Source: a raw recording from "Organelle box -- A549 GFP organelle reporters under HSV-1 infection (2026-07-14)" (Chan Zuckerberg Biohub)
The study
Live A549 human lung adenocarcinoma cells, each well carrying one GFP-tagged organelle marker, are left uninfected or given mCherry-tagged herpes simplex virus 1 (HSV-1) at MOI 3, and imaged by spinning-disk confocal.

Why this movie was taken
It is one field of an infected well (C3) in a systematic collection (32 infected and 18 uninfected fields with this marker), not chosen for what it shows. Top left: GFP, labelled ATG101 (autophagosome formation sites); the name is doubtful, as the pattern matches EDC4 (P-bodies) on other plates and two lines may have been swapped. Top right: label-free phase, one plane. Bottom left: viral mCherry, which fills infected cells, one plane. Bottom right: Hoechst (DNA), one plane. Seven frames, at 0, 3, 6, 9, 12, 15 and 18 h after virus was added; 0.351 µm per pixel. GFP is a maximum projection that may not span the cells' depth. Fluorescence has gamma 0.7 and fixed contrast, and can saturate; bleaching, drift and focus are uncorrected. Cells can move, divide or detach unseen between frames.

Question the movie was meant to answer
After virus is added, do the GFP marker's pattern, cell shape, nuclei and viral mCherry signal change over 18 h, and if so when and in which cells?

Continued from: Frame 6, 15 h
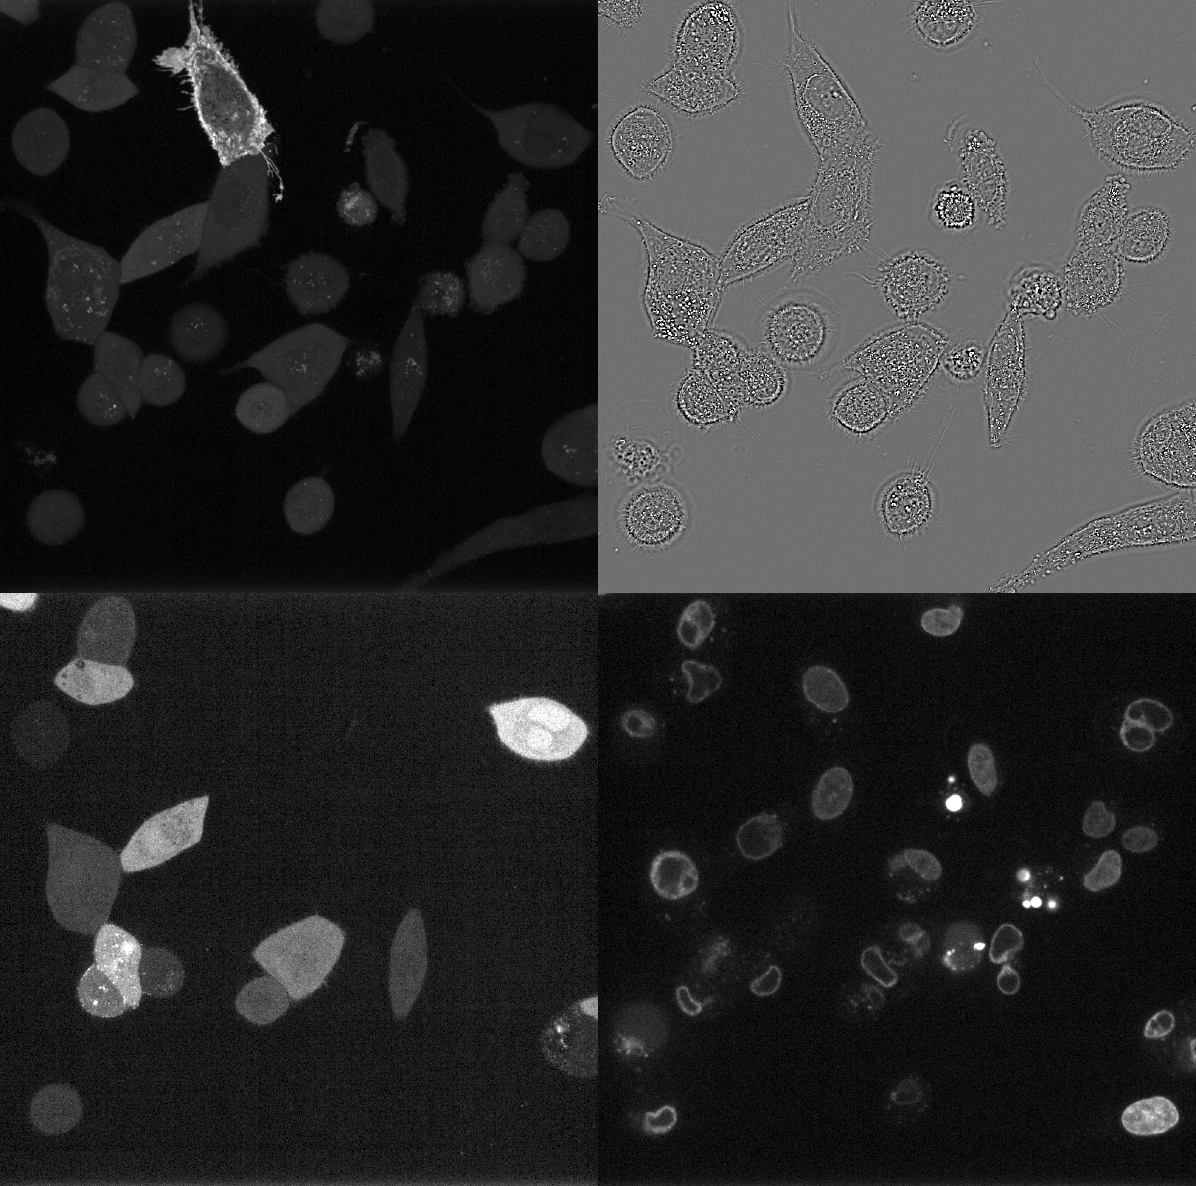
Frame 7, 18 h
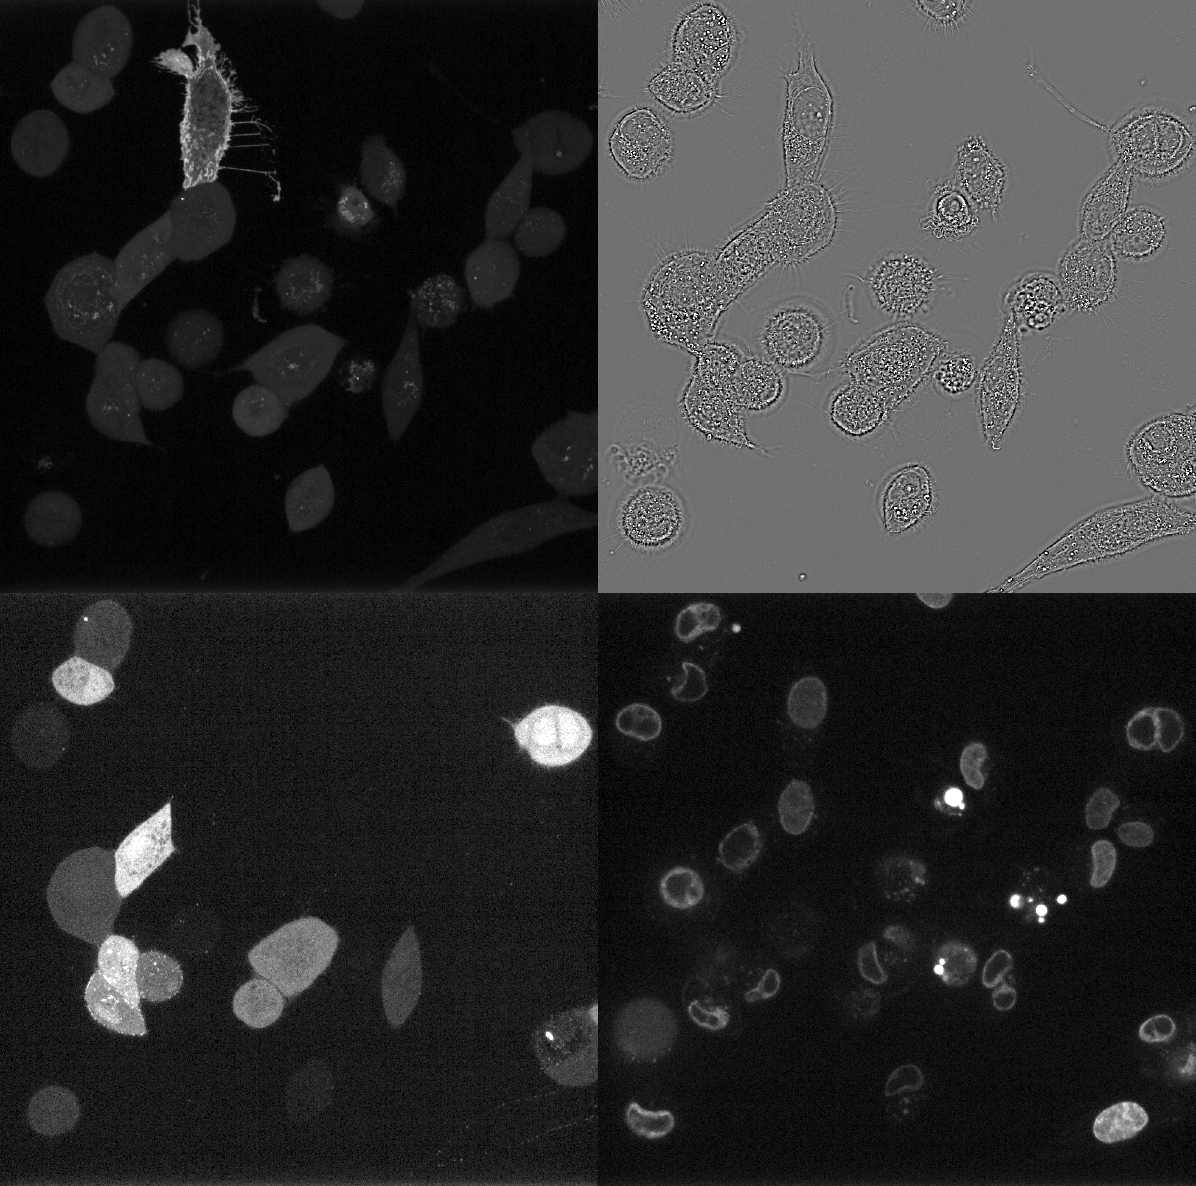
Infected cells are progressing without visibly dying: mCherry keeps rising in late starters, doubling in the small sphere touching the central cell, and the sphere near the lower margin and another between the left cluster and the central cell have just become faintly positive. The right-hand spindle stays on a low plateau, while the large left cell is still rising slowly at a low level.

In the spindle that brightened at 15 h, mCherry remains about a fifth higher in the Hoechst-poor nuclear interior than in the cytoplasm, as in the margin cell. The nuclear share is therefore steady while total mCherry climbs, which fits early entry into the nucleus better than a late move there. The margin cell's two hollow nuclei are pressed together, their chromatin rims forming a bright partition that excludes mCherry.

The margin and left cells have withdrawn their processes and rounded again, while the lower cell of the left cluster has spread out a tail. Adhesion is therefore fluctuating. The overexpressing cell's flat neighbour has also rounded, still without mCherry and with an evenly stained nucleus.

Diffuse GFP has fallen to about half its 0 h level, including in mCherry-negative cells, while uninfected fields end near or above theirs; host shutoff could contribute. GFP puncta now partly encircle the left cell's nucleus, but are also prominent in the mCherry-negative spiny sphere, so their reorganisation does not simply follow mCherry.

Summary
HSV-1 delivers its genome to the nucleus and takes over gene expression there, while the infected cell changes its adhesion and nuclear architecture. At 0 h these A549 cells formed a loose, spread sheet without viral mCherry. Retraction began by 3 h and rounding was widespread by 6 h, when mCherry was only just detectable in two cells. At 9 h expression became strong in a few cells, led by the binucleate sphere at the sheet's margin. Others followed up to 18 h, some rising steeply and some levelling off low. Cell cover halved from 55% to 26% of the field, while four uninfected fields filled in to 83–97%. From 9 h, nuclei of many positive cells became Hoechst-poor with bright rims, probably as replication compartments pushed chromatin outward. Where measured in bright cells, these interiors held about a fifth more mCherry than the cytoplasm. Several cells respread and rounded again, so adhesion was fluctuating rather than simply lost. GFP puncta dimmed by 3 h, as in uninfected cells, then stood out again and became coarser and perinuclear in some cells as diffuse GFP fell. A few mCherry-negative cells died, but no clearly positive cell visibly did.

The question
The movie answers largely yes. Viral mCherry clearly changes: it is absent at 0–3 h, barely detectable in two cells at 6 h, strong in a few at 9 h, and spreads and strengthens through 18 h, while the overexpressing cell and some others stay negative. Nuclei change clearly from 9 h, mainly in positive cells, and hollow nuclei are absent from the uninfected fields. Shape changes from 3–6 h in both later-positive and still-negative cells; uninfected cells spread instead, so exposure to virus is the likely cause. The GFP loss at 3 h is not specific, since uninfected fields show it equally. The later contrast between puncta and diffuse GFP, and the halving of diffuse GFP, are not seen in uninfected fields but do not follow mCherry cell by cell. The marker's doubtful identity, rounding and depth coverage limit what its puncta mean.

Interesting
1. Visible deaths occurred in mCherry-negative cells (6–9 h and 15 h), while positive cells survived. From other work, HSV-1 blocks apoptosis (PMC4859980), so productive infection might protect cells, or early infection might kill some before reporter expression. Low confidence, given few deaths and some before infection could act. Test: caspase reporter with viral-genome labelling, against uninfected wells and a virus lacking US3.

2. Nuclear remodelling and mCherry level are partly uncoupled: the large left cell has a strongly rimmed nucleus but low, slowly rising mCherry. Genome replication may proceed while expression of the tagged protein lags. Moderate confidence in the pattern, low in the cause. Test: stain ICP8 and a late protein, and measure infectious output, in cells tracked live.

3. Diffuse GFP halved over 18 h, in mCherry-positive and -negative cells alike, while uninfected fields ended near or above their starting level. Host shutoff, which other work ascribes to vhs and falling host transcription (PMC7925104), could starve the marker in cells that never reach visible mCherry; rounding out of the imaged depth is the alternative. Moderate confidence in the loss, low in the cause. Test: full-depth stacks, a virus lacking vhs, and a stable fluorescent protein as control.

